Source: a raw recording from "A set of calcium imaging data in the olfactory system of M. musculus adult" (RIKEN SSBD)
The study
In vivo two-photon GCaMP imaging at several levels of the adult mouse olfactory system, comparing activity during nasal airflow (natural breathing, artificial sniffing or continuous flow) and during odors at several dilutions.

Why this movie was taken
It is one recording of many, here with an increase in nasal airflow (rates unknown) as the stimulus; the record also lists an amyl acetate 1:2000 recording. The tissue is olfactory bulb glomeruli; mitral/tufted cell dendrites are inferred as the labelled structure, and the GCaMP variant and mouse genotype are not given. Artificial sniffing is inferred at one cycle per 0.6 s. Stimulus times are not recorded; onset near 43 s is inferred from other sampled trials of the series, and the end is unknown. Both panels show the same 425 x 24 µm strip, 0.66 µm per pixel. Top: fluorescence in gray. Bottom: dF/F against the mean of 36-41 s (black no change, red +30%, yellow +80%, white +150% or more, blue -25%, cyan -50%), with 4 µm blur and no detector offset subtraction. 277 frames, 0.101 s apart, each the mean of 3 scans, cover 36.0-63.8 s of a 70 s recording. No motion or bleaching correction, so tissue movement can mimic signal changes.

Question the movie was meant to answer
Does glomerular calcium signal change when nasal airflow is increased, and if so where, when and in which direction?

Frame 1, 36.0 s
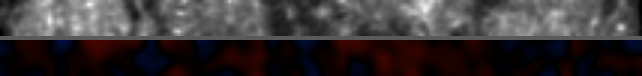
The strip crosses several glomeruli of the olfactory bulb, the neuropil balls where axons of sensory neurons sharing one odorant receptor synapse onto mitral and tufted cell dendrites. GCaMP is probably in those dendritic tufts, so its fluorescence would report calcium entering through synaptic receptors and voltage-gated channels when the tuft is excited. Periglomerular and short-axon cells inhibit both the tufts and the sensory terminals, so a glomerulus can be driven or suppressed. In other work, many olfactory sensory neurons also respond to mechanical force, which lets airflow alone excite the bulb and lock its activity to the sniff cycle. The experiment will raise nasal airflow and ask which glomeruli follow and in which direction.

For now the tissue is at rest under its ongoing airflow. Resting GCaMP fills broad, mottled patches of neuropil, probably individual glomeruli, separated by dim gaps that may hold unlabelled juxtaglomerular cell bodies or vessels. Calcium sits close to the baseline mean: the departures are weak, of both signs, and divide single patches rather than following their borders. Such patchiness fits noise, slight tissue movement or small spontaneous fluctuations, and one frame cannot separate these. No glomerulus is clearly activated or suppressed as a unit.

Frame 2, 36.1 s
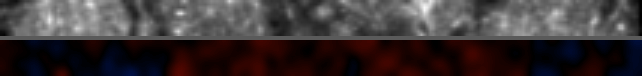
The glomeruli are still under their ongoing airflow, but a small calcium rise is already shared by part of the strip. The second glomerulus and the neuropil around the bright process near mid-strip are each about 4% above baseline, several times the frame noise of about 1% for a whole glomerulus, while the first and the far-end glomeruli sit at baseline. The rise fades toward the gap beside the first glomerulus, so it partly respects glomerular borders, although weak signal also fills the dim zone between the raised areas.

A rise this small and broad could be the start of a sniff-locked wave of sensory input exciting several tufts, with other glomeruli not yet reached. If so, it should recur about every six frames, at the inferred 0.6 s cycle, which two frames cannot test. The finer spots that change sign between neighbouring frames are more likely noise or slight tissue movement.

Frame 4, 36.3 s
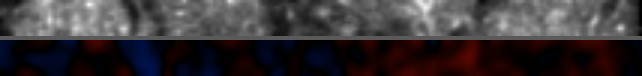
Calcium is moving through the glomeruli at different times. The second glomerulus, raised by about 4% a moment ago, is back at baseline after 0.2 s, whereas the glomerulus around the bright process is still about 4% up and the far-end glomerulus has climbed from zero to about 2%. The first stays at baseline. A staggered sequence like this is what one sniff would produce if sensory input reached each tuft at its own latency, so the quick loss in the near half does not argue against a shared sniff-locked wave. In other work, GCaMP in mitral/tufted tufts shows separate calcium transients for individual inhalations, with latencies that differ between glomeruli [PMC8059884].

The clearest dip, about 5%, sits in the dim gap between the first two glomeruli, where there is little labelled dendrite to suppress. Because resting fluorescence is low there, a slight shift of the neighbouring neuropil, probably from breathing or pulse, would produce a large fractional change. Inhibition is therefore the less likely reading.

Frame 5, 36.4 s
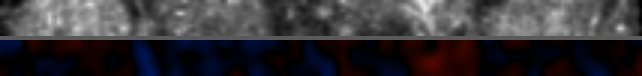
The sniff-like wave is passing its later glomeruli. The far-end glomerulus has fallen back to baseline within 0.1 s of its small peak, while the tuft around the bright branching process and the neuropil just beyond it still hold about 5% more calcium than the baseline mean. The second glomerulus, the first to rise, is now about 2% low, and the first glomerulus is just edging upward. Sensory input arriving with a different latency in each glomerulus, followed by quick calcium clearance, fits this order. The changes are only a few percent, and a single cycle cannot separate such a wave from chance fluctuation.

A small shift of so bright and sharp-edged a process could add to its local signal. The dip in the gap between the first two glomeruli also persists, narrower. The faint fall in the second glomerulus is better read as the trough after its own rise than as inhibition of its tuft.

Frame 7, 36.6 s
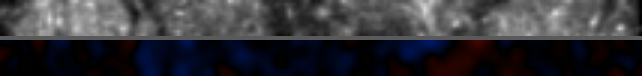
Most of the glomeruli are now between waves of input. The second glomerulus has been 2-3% below its baseline mean for about 0.2 s, and the glomerulus around the branching process has dropped from about +4% to zero in 0.2-0.3 s, while the first has just had a rise of about 2%. Low calcium after a brief rise is what a tuft shows between sniffs, as clearance outpaces input, and nothing points specifically to inhibition.

Around the branching process the fall is not uniform: the process and the side facing the second glomerulus are slightly below baseline, while the neuropil just beyond it is still about 3% up. Paired changes across a sharp-edged dendrite can come from a small displacement. However, the fall on one side with the other lagging would also fit dendrites of one tuft emptying at slightly different times. If the wave is sniff-locked, the next one should begin in the second glomerulus and the process area from about 36.7 s.

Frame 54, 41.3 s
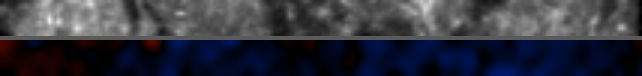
The resting glomeruli have been following the sniff all along. Over about five seconds each glomerulus rises and falls with a period of 0.60 s, by roughly 4-5% from peak to trough, and each at its own moment. The second glomerulus peaks first, the far-end glomerulus and the one around the branching process about 0.1 s later, and the first about 0.27 s after the second, nearly in antiphase with it. The timing steps at glomerular borders and is nearly uniform inside each one, as expected if each receptor's sensory axons deliver input with their own latency. In anesthetized rats, deodorized air drawn through the nose is enough to set up a slow rhythm in the bulb, which is absent without flow [PMC3027679].

Movement is a poor explanation: the tissue shifts sideways by less than about 0.05 µm over the cycle, too little to change a glomerulus by this much, though focus was not measured directly. None has taken on a lasting activated or suppressed state. The largest resting pulse, about +11% along the branching process near 39.9 s, sets the size an airflow response must exceed and outlast.

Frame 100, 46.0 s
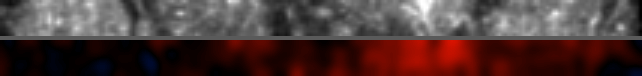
Most of the strip responded to the airflow increase abruptly, within about one sniff. After a small pulse at 43.3-43.6 s, no larger than the biggest at rest, calcium climbed from about 43.75 s in the second glomerulus and the one around the branching process, reaching +25-30% by 44.05 s. The far-end glomerulus rose more slowly to about +17%. The first stayed near its baseline, so the drive stops sharply at one border. Such selectivity fits stronger mechanosensory input to some receptor types, but trace odor in the air could do the same.

The activated tufts then diverged. The second glomerulus lost most of its rise in about 2 s, to below +10%, while the process glomerulus still held about +20% at 46 s and has only begun to ease. Faster adaptation of one set of sensory neurons, or stronger presynaptic inhibition there, could explain this. The response also rides on the sniff: pulses every 0.6 s swing by about 8% in the process glomerulus and 12% in the second, two to three times the resting swing. The neuropil rises on both sides of the process, which is probably a dendrite inside its own glomerulus, and which a small shift could not imitate.

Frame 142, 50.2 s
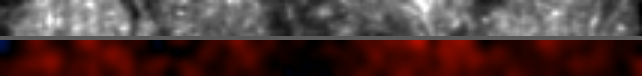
The airflow response has outlasted the resting swings, but it is waning unevenly. The glomerulus around the branching process averaged about +17% per sniff at first, fell to about +9% by 48 s, revived to about +18% near 49.4 s and is now close to +10%. It never reached baseline, so its tuft is still driven. A slow decline with one revival fits adapting sensory input whose strength still varies, and no single sniff shows it. The second glomerulus has settled into pulses of about 9% riding on a raised mean of 5-12%, and the far-end glomerulus has fallen to a few percent.

The first glomerulus, silent in its mean so far, now pulses to about +10%. At each sniff the second glomerulus peaks first, the process and far-end glomeruli about 0.1-0.2 s later, and the first about 0.25 s after the second, the same order as at rest. The second therefore crests at about +15% while the first is at its trough. Glomerulus-specific latency of sensory input is enough to explain this alternation, and periglomerular inhibition could sharpen it. Breathing-driven focus shifts are a poor fit, because the timing changes at glomerular borders.

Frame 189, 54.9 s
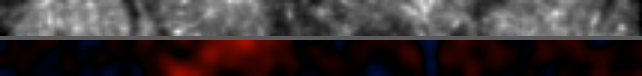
The excitation around the branching process has run out. It stayed at about +5-9% per sniff until a last pulse of +15% at 53.7 s and has hovered near +1% since 54.1 s. The far-end glomerulus was already at baseline from about 52.3 s. Adaptation or the end of the airflow increase could explain this; the unrecorded stimulus end leaves both open.

The second glomerulus now carries the clearest calcium signal, as a pulse and not a steady rise. Its neuropil climbed from near baseline to about +16% within 0.3 s, then eased. The signal drops at the glomerulus's borders, which fits a burst of sensory input to one tuft, and the thin process that brightens within it is probably one of its dendrites, though a small focus change could add.

The first glomerulus has kept pulsing on many sniffs, to +8-12% at 50.9-52.0 s and +10% at 54.3 s, without a lasting rise of its mean. It peaks about 0.27 s after the second, so the two alternate as they did at rest. The opposition is thus a fixed difference in sniff phase, and inhibition between glomeruli is not needed to explain it.

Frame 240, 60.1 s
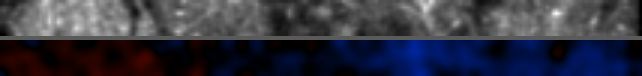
The glomerulus around the branching process has crossed from excitation to below its resting level. From 56.5 to 57.7 s the process itself pulsed to +13-18% with much weaker change in the surrounding neuropil, as if one dendrite were the last to be driven. The whole glomerulus then fell steadily from about +8% at 57.7 s, through baseline near 58.1 s, to about -10% at 58.6-58.7 s, and has stayed 5-13% low since, deepest at the process. Loss of sensory drive if airflow was reduced, adaptation, or lingering periglomerular inhibition could each explain this. Bleaching or slow focus drift could add to it, although the process keeps its place and outline. The second glomerulus ended its pulses near 56 s and sits a few percent below baseline, as does the far-end one.

The first glomerulus still bursts: it pulsed to about +10% at 57.3 and 57.9 s and to +15% at 59.7 s, rising within 0.2 s and mostly fading over the next 0.2-0.3 s. Each burst fills its neuropil and stops at its border, at the sniff phase it has kept throughout, which fits input to one tuft and argues against movement. The second barely dips as the first peaks, so this burst does not visibly suppress its neighbour.

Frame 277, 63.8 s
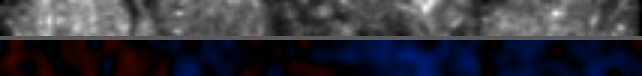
The glomerulus around the branching process still holds less calcium than at rest, while the others have settled nearer baseline. Its deficit averages about 8%, and 10% along the process, with no recovery over 3.7 s. The far-end glomerulus is about 2-4% low, the second about 2% low, and the first is back at zero.

The larger bursts have gone, but sniff locking has not. The second and process glomeruli still rise and fall by about 4% every 0.6 s and the first by about 3%, close to the swing before the response. Artificial sniffing evidently continues, so any fall in sensory drive is probably a return to the earlier flow and not a halt. The lasting deficit sits in a tuft that was strongly raised early on and fades near its borders, so uniform bleaching is a poor explanation. GCaMP kinetics alone would not push signal below rest either. Adapted sensory neurons or lingering periglomerular inhibition could do so, but the dip is deepest at the bright process, where a slow focus shift would also show most.

Overall, this trial suggests that airflow excites selected glomeruli, with one later falling below rest. A single uncorrected trial cannot prove suppression.

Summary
Olfactory sensory axons excite mitral/tufted dendrites in each glomerulus, while juxtaglomerular cells inhibit both. GCaMP, probably in the dendritic tufts, reports the resulting calcium. From 36 to 43 s the glomeruli kept a steady mean but followed the sniff: each swung by about 4-5% every 0.60 s, at its own phase. From about 43.75 s the second glomerulus and the one around the branching process rose together to +25-30% by 44.05 s, and the far-end one to about +17%; the first did not rise in its mean. The second glomerulus lost most of its rise within 2 s. The process glomerulus held about +20% until 46.5 s, revived near 49.4 s, then stayed below +10% on average until it reached baseline at about 54 s, with brief pulses until 57.7 s. The first glomerulus pulsed from 50 s, up to +15% at 59.7 s. Between 57.7 and 58.7 s the process glomerulus fell to about 10% below baseline, possibly when airflow was reduced, and stayed about 8% low to 63.8 s. Sniff locking continued throughout.

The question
The movie answers it largely for this trial. Calcium rises after the inferred airflow increase in three of four glomeruli, unequally. The rise starts about 0.7 s after the inferred 43 s onset, takes about 0.3 s in the two strongest, and exceeds the largest resting pulse (+11%) two- to threefold. It adds a raised mean and, early on, a larger swing at each sniff in the two strongest glomeruli, without changing the 0.6 s rhythm or the order in which glomeruli peak. The swing is far too large for the sideways movement present and its timing steps at glomerular borders. A lasting decrease appears only after 58 s and mainly in one glomerulus. It is weak evidence for suppression, because in the amyl acetate recording of the same strip this glomerulus drifts about 8% below baseline just before the odor response. Unrecorded stimulus times, possible trace odor, unmeasured focus and a single trial prevent a firm causal answer.

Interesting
1. The process glomerulus falls from its last pulse to a lasting deficit within about a second. Loss of tonic drive, adapted sensory neurons or lingering inhibition could produce this, but so could a slow change of state like the one in the odor recording. Confidence is low. In other work, calcium suppression in tufts nearly always came with reduced glutamate input [PMC8059884], so imaging glutamate and calcium together while recording flow, with a calcium-insensitive label for focus, would separate these.

2. The second glomerulus fades in about 2 s while the process glomerulus stays strong for about 3 s and weakly active for ten. Receptor-specific sensory adaptation or growing presynaptic inhibition could explain that. After long odor exposure, loss of glomerular response was mainly peripheral [PMC4585128]. Confidence is high for the difference and low for the cause. Comparing calcium in sensory terminals and tufts, with and without GABA-B blockers, would locate it.

3. The first glomerulus peaks about 0.27 s after the second, nearly in antiphase, before, during and after the response, and also before odor in the amyl acetate recording. Confidence is high that these are fixed sniff phases. Whether sensory latency or inhibition sets them is unknown. The first also begins its larger pulses only at about 50 s, as its neighbours fade, so release from their inhibition is one guess. Recording sniff phase with terminal calcium, and blocking GABA receptors, would test both.

